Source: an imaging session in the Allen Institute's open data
# The neuron that would not switch off

A mouse was asked to earn water with one neuron in its motor cortex. When the cell became active, a spout slid towards the mouth. When the cell fell quiet again, the next trial could begin. The second step proved surprisingly hard. After some rewards the neuron stayed bright for as long as 84 seconds, while the mouse licked at an empty spout. Such stalls consumed a quarter of the session.

The neuron was no oddity. Nearly all of its 50 recorded neighbours also passed through episodes of raised calcium lasting tens of seconds, each largely on its own schedule. On top of these slow episodes ran a fast, shared rhythm of trying and drinking. Both shaped the chosen neuron's success. Rewards came faster as the session went on, but the neuron became no more active overall, and a change in the rules explains part of the gain.

## The circuit and the task

The cells lay 125 micrometres deep in primary motor cortex, in the upper part of layer 2/3. Excitatory neurons in this layer combine input from sensory cortex, thalamus and one another, and pass the result to the deeper cells that command movement. In this five-month-old female they made jGCaMP8s, a protein that brightens when firing lets calcium in. A two-photon microscope followed 51 hand-picked cells, 30 times a second, for 26 minutes. Brightness is given here as a percentage above each cell's quiet baseline, and changes as points on that scale.

One cell, the conditioned neuron, controlled the spout. A tone opened each trial. Whenever the cell's brightness exceeded a threshold, the spout advanced, following the signal by one or two tenths of a second. If it arrived within ten seconds, a lick released water. The spout then stayed in place until the cell had dipped below threshold for a fifth of a second, and the next trial began about two seconds later. The mouse won 85 of 126 trials, in a median of 2.0 seconds.

The rules changed along the way. After trial 35 the experimenter raised the threshold from 17% to 30% above baseline. In four later steps, the brightness needed for full speed rose from 62% to 289%.

Other work shows that mice learn this task within tens of trials, and that the conditioned neuron gains more activity than most of its neighbours (Daie and colleagues, 2026, bioRxiv preprint). That study also found that lingering activity lengthened the pause between trials, by about a second on average. The measurements below come from this one session in one mouse.

## The conditioned neuron stayed bright when it could earn nothing

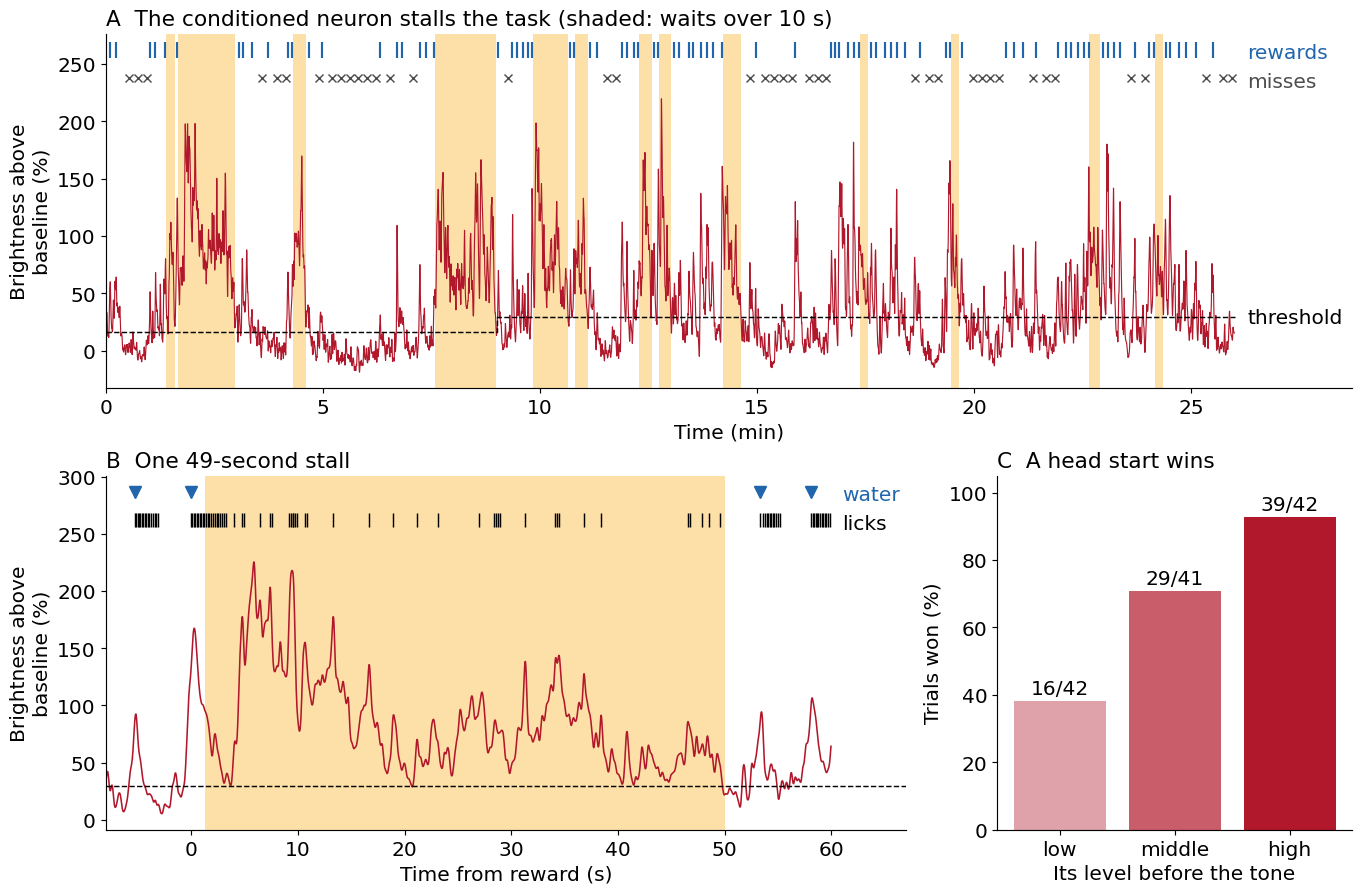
After a typical reward, the conditioned neuron held up the next trial by only 1.3 seconds. After 13 of the 85 rewards it did so for more than ten seconds, the three longest waits being 84, 79 and 49 seconds. These stalls added up to 368 seconds, or 24% of the session.

A stall is bright by definition, but the cell did not merely hover at threshold. It averaged 85% above baseline. That matches the 84% it reached at the moment the spout arrived in a winning trial, and dwarfs the 7% it managed during failed trials. Two thirds of all its signal above the 30% level came while the task was waiting for it to stop. Only 14% came while it could steer, partly because a strong burst soon ends the steering period.

A stall was more than the fading tail of the winning burst. On average the cell sagged as the mouse drank, to 69% at two to three seconds after the reward, and then climbed back to 100% at four to six seconds. This second wave appeared in 10 of the 13 stalls. A decaying indicator cannot brighten again, so something was admitting or releasing fresh calcium.

The mouse kept checking the dry spout, about 17 times a minute. One might suspect a vicious circle in which each attempt excited the cell and prolonged the wait. The evidence is against licking as the cause. The cell was back at its previous level one to two seconds after a dry lick, and still averaged 76% between licks. Nor was the whole field aroused. The other cells averaged 25% during stalls and 24% outside them, although eight individually ran higher and five lower. The likeliest source is a sustained drive, or a sustained excitability, confined to a few cells.

## Its slow state foretold the next trial

The state that blocked the task also won it. When the conditioned neuron was in its lowest third of brightness just before the tone, the mouse won 16 of 42 trials, and those wins took a median of about six seconds. From the middle third it won 29 of 41. From the highest third it won 39 of 42, in 1.3 seconds. Twelve of the 13 trials that followed a stall were wins.

Outcomes therefore came in streaks. A win followed 75% of wins but only 50% of misses. Such streaks are easily read as swings in attention or thirst, and the typical neighbour did dim, from 16% to 11%, during the longest run of misses. Yet from trial to trial the surrounding circuit gave little warning. On held-out trials, the conditioned neuron's level before the tone ranked a win above a miss 79% of the time. All 50 other cells together managed 56%, where chance is 50%.

The mechanism is probably simple. This cell changed state more slowly than trials went by. Its dip below threshold released the task without necessarily ending the episode, so the next trial inherited a head start. In 37 of the 42 trials in the highest third, the cell was already above threshold before the tone, and needed no further push to move the spout.

## Almost every cell had long episodes of its own

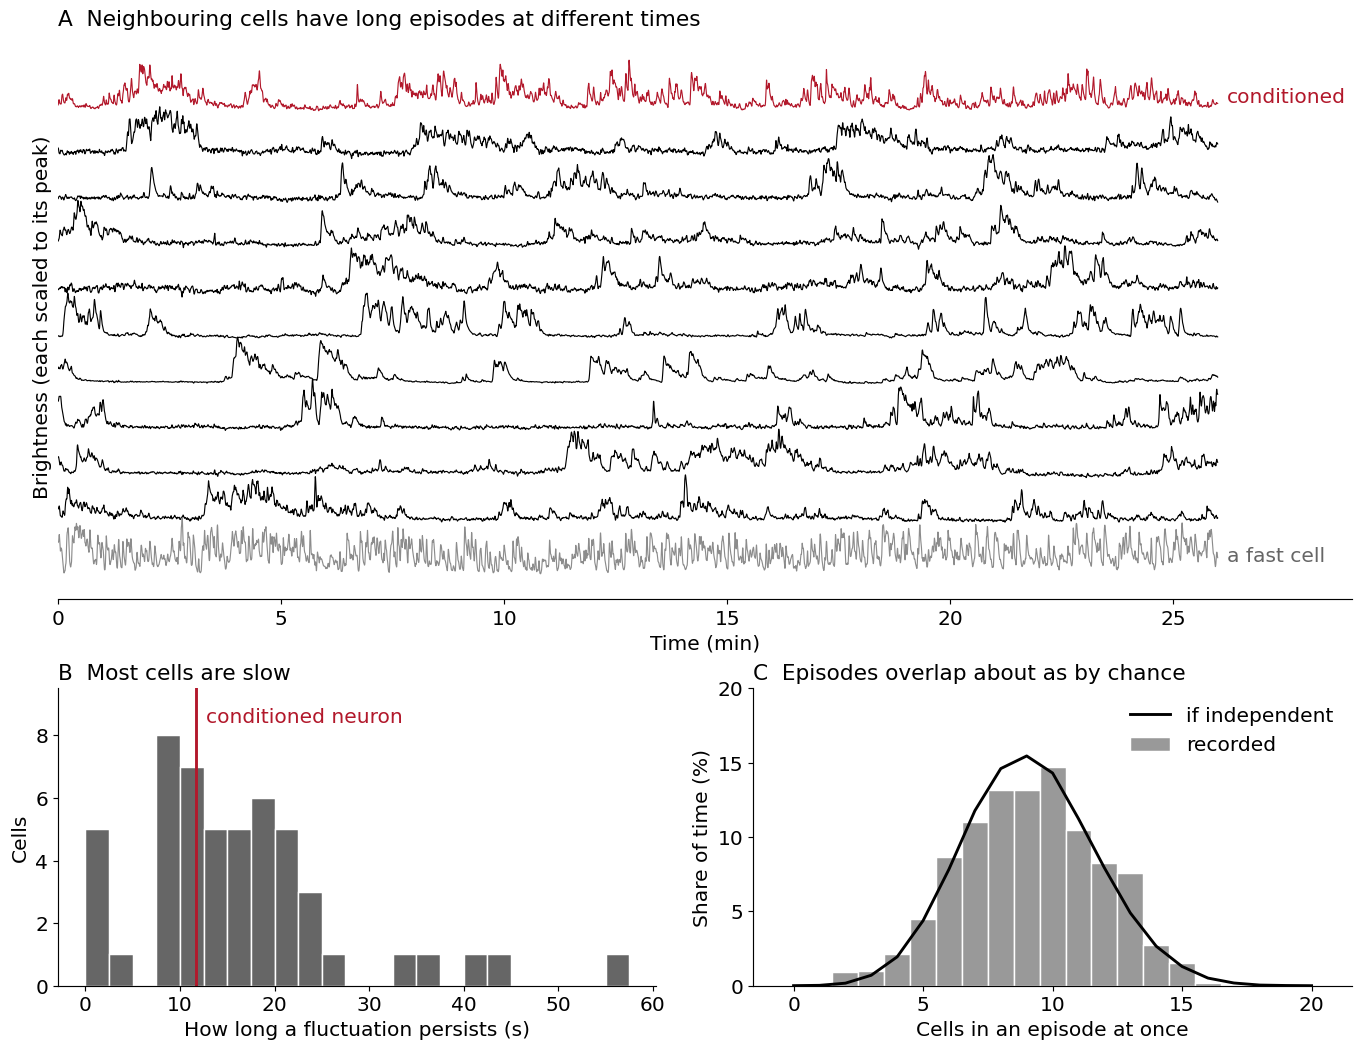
Call an episode any stretch of at least ten seconds spent more than 30% above baseline. Then 48 of the 51 cells had episodes, 528 in all. The median one lasted 20 seconds and, at its peak, doubled the cell's brightness. Twenty-one cells had at least one that lasted over a minute.

A measure that needs no threshold agrees. The time over which a cell's brightness lost most of its resemblance to its earlier value had a median of 15 seconds, and exceeded five seconds in 45 cells. Only four cells were quick, at under two seconds. The conditioned neuron, at 12 seconds, was ordinary. It had also stayed bright for a full minute in a brief, aborted run before the session, when a different cell apparently controlled the spout. Its long episodes therefore seem to predate this session's conditioning.

The episodes did not sweep through the population together. About nine cells were in one at any moment, and that number varied scarcely more than it would for independent cells (a standard deviation of 2.7, against 2.6). Slow fluctuations in pairs of cells had an average correlation of 0.01. Some pairs did rise together or alternate, but the rest of the population predicted only about 12% of a typical cell's slow variation. The conditioned neuron was the most predictable, at about 40%, perhaps because its state set the pace of rewards for all the others. The timing of tones, rewards and licks explained about 1% of a typical cell's total variation, and measured brain motion explained none. A common change in arousal, focus or background glow would be expected to affect many cells at once, so it is a poor explanation.

What sustains an episode is unknown. The indicator normally fades within a fraction of a second (Zhang and colleagues, 2023, Nature). Here large peaks took a median of 2.6 seconds to fall by half, which is slow but far shorter than an episode. Prolonged or repeated firing is the natural reading. In slices of rat prefrontal cortex, layer 2/3 pyramidal cells can sustain their own firing when acetylcholine receptors are stimulated, using a long-lasting inward current (Hagger-Vaughan and colleagues, 2024, PLoS One). A similar mechanism here would give each cell its own schedule, but that is a guess.

The preparation could also be responsible. Hand-picking may favour bright, persistently active cells, and heavy indicator expression can slow calcium signals. This mouse had also received a virus carrying the light-gated channel ChRmine three months earlier. Imaging light can act on channels of this general kind (Russell and colleagues, 2026, Neurophotonics), though whether these cells carried it is unknown. The episodes should not be assumed typical of undisturbed motor cortex.

## Trying and drinking engaged opposing groups

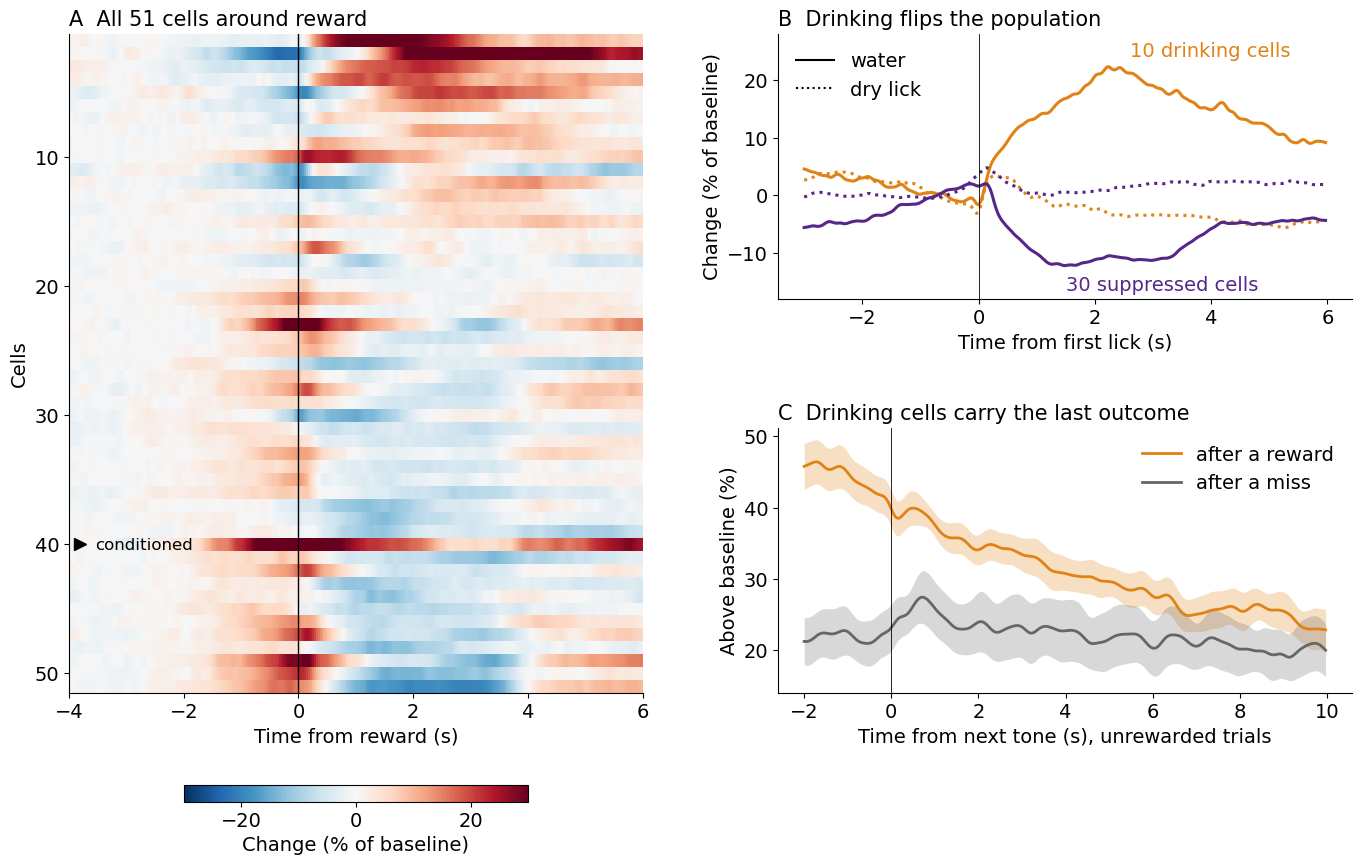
Over a second or two, the same cells were well coordinated. As the spout made its final approach, 23 of the 50 neighbours brightened reliably, by a median of seven points. The conditioned neuron rose by 34 points, more than any other, as expected when its own rise defines the moment. The mouse seems to have been recruiting a broad group to which the useful cell belonged.

Water reversed the pattern. The mouse drank in a bout of about 14 licks over two seconds, and 30 of the 50 neighbours dimmed, including 20 of the 23 that had just risen. This was more than the end of the rise, since 22 cells fell reliably below their level before the approach. The 30 went from 20% above baseline beforehand to 25% during the approach, fell to 13% during drinking, and recovered about four seconds after the reward, often as the next trial began. The suppression was equally deep in the first and second halves of the session.

Ten other cells brightened, by an average of 17 points. The clearest of these drinking cells peaked at different times, from 1.3 to 3.0 seconds after the first lick. The strongest rose by 82 points and peaked at three seconds, after licking had usually ended. Across the population, the more a cell rose during the approach, the more it tended to fall afterwards (a correlation of −0.57, with the two responses measured on separate trials).

Touching the spout was not enough to produce the reversal. One to two seconds after the start of 114 dry lick bouts, neither group had changed by more than two points. Dry bouts were brief, however, typically two licks, so the cells could be responding to water, swallowing or sustained licking. The reversal was intact at moments when the brain was still. Much of the shared rise and fall may belong to the axons and dendrites around each cell body. The rise was about the same whether a cell was otherwise quiet or active, and the dimming measured ten points in the quiet state and 15 in the active one.

A plausible mechanism is a switch between two motor programmes. Input that accompanies effort would excite the larger group. Drinking would withdraw that input or recruit local inhibition, while exciting the smaller group. This would also explain the shape of a stall: drinking briefly holds the conditioned neuron down, and its second wave arrives just as the suppressed group recovers.

## Drinking cells carried the outcome into the next trial

The drinking cells outlasted the drink. Their average response fell to half its peak about five seconds after the reward, or seven to eight once the overlap between successive rewards is allowed for. The next tone typically came after 4.7 seconds. Just before that tone they stood 42% above baseline if the last trial had been won, and 22% if it had been lost.

At that moment the 50 neighbours together distinguished a preceding win from a preceding miss 97% of the time on held-out trials, although after a win the mouse had usually only just stopped drinking and the spout was still at its mouth. A weaker difference survived the withdrawal of the spout. In trials that brought no new water, the drinking cells stood at 29% against 22% four to six seconds after the tone. When the tone came more than 13 seconds after a reward, little of their response was left. The same cells that said almost nothing about the coming outcome thus held a fading trace of the last one.

A lingering signal of this kind could help a circuit connect a reward with the activity that earned it. This session does not show that it was used that way. Slow clearance of calcium after a burst during drinking would leave a similar trace without any continued firing.

## Performance rose, partly because the rules changed

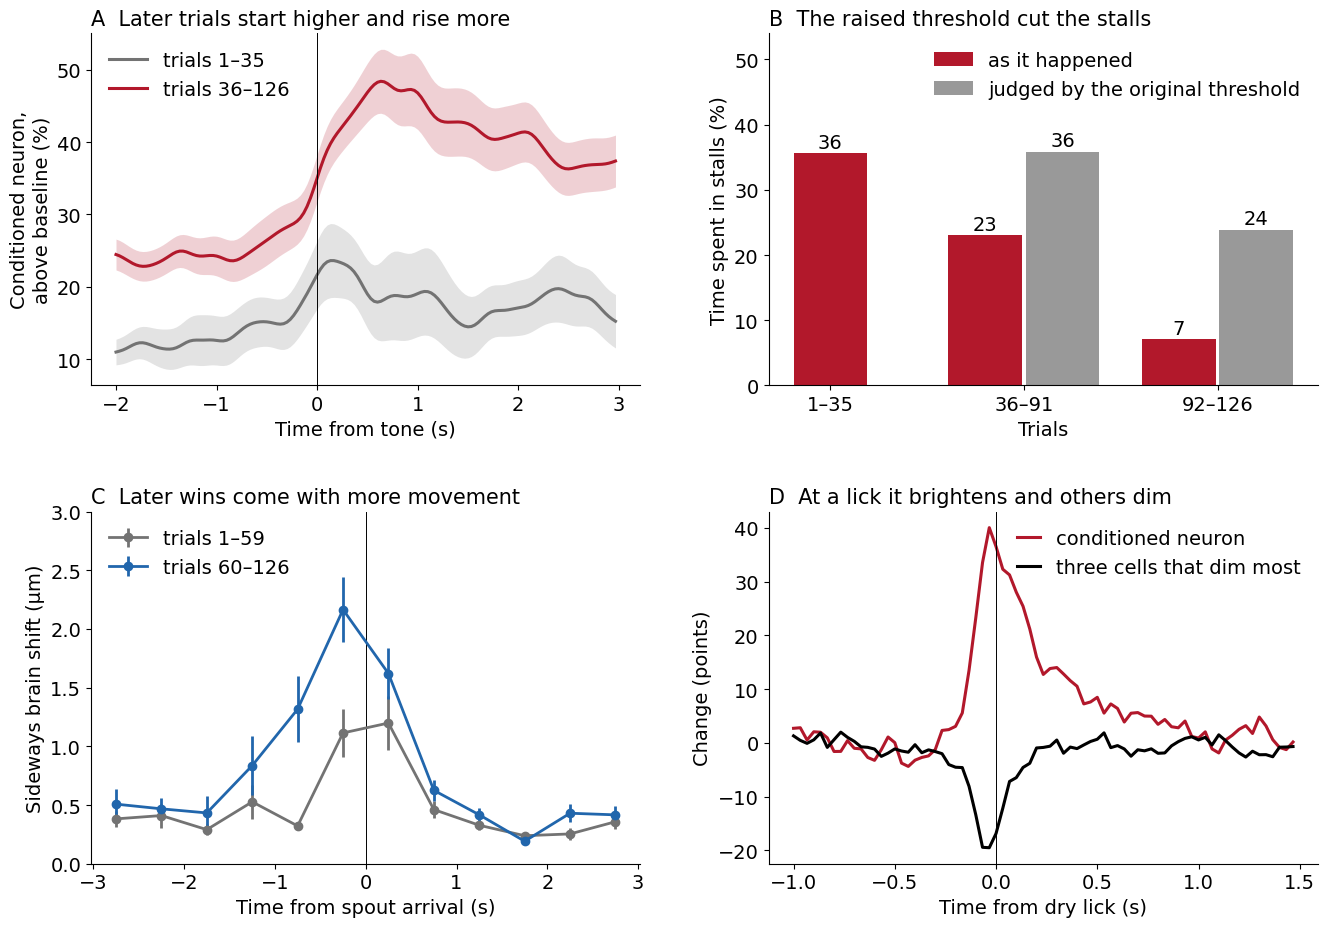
In the first 35 trials, the conditioned neuron rose by five points at the start of a trial. In the remaining 91 it rose by 20. Its average level while steering went from 5% to 24% above baseline. Yet its average over all time, pauses included, stayed put, at 40% and then 41%. Stalls filled 36% of the time during the first 35 trials and 7% during the last 35. Rewards rose from 2.2 to 3.8 a minute. The share of trials won went from 57% to 71%, a difference too small to be sure of.

It looks as though the cell learned to move its activity out of the waits and into the trials. But the raised threshold, which made the spout harder to move, also made a wait easier to end. Judged by the original threshold, the cell would still have stalled the task for 31% of the time after trial 35, and for 24% during the last 35 trials. Released sooner, it began trials brighter, at 24% instead of 12%. Its level after the tone gained 25 points, but only about ten between trials that started equally bright, too few to be sure of. After misses, which imposed no wait, its rise grew only from three points to eight.

The early period also included a slump in trials 21 to 35, when the cell showed no rise at the tone. Against the first 20 trials alone, the gain was from 10 points to 20 and was statistically uncertain. The response grew no further after trial 36. A cell with such slow swings can mimic part of a learning curve.

Some learning remains possible. The mouse won 18 of the 27 trials from 92 to 118. Under those harder rules, the cell's activity in the first 35 trials would have won only about nine, although those trials started lower and demanded less. The change was also concentrated in a few cells. The median neighbour's response at trial start grew by about one point, but two neighbours gained slightly more than the conditioned neuron did. This resembles the sparse changes reported by Daie and colleagues, who linked them to altered connections within motor cortex. This recording cannot show whether any connection changed.

## Movement accompanied part of the winning signal

As the task hardened, the mouse appears to have put more of its body into it. In the second before the spout arrived, the brain shifted sideways by more than a micrometre in 11 of 41 wins up to trial 59, and in 25 of 44 wins afterwards.

These small shifts could matter, because the spout obeyed brightness, whatever its cause. Along one axis, the conditioned neuron brightened by about eight points per micrometre of displacement, among the steepest dependences in the 51 cells. At the instant of a dry lick it jumped by about 40 points. At the same instant three other cells dimmed by about 20 points and recovered within about a fifth of a second. Such brief, opposite blips suggest cell bodies sliding within their measurement outlines, although the conditioned neuron's longer tail suggests some real firing as well.

Motion does not account for the main results. With the brain still, the cell averaged 83% during stalls and 50% just before a win, against 5% during misses. Its response at trial start had also grown before the extra movement appeared. But depending on how it is estimated, a fifth to two fifths of the cell's early-to-late gain in brightness after the tone went along with movement. That share could be optical artefact, real firing that accompanies movement, or both. The reward rule could not tell them apart, and may have reinforced both.

## What the session suggests

Three things seem to have set the brightness of this one neuron: a slow state that only a minority of neighbours shared, a fast cycle of effort and drinking that most of them shared, and a smaller contribution tied to movement. The mouse seemed able to call on the fast drive, but showed little sign of being able to end a slow episode. A high state delivered quick wins and long waits, and a low state delivered runs of failure. Whether the episodes reflect persistent firing in healthy cortex is the main open question, and answering it would take electrical recordings from such cells. No record of limb movements or pupil size was available, nor any traces from a period of rest without the task.

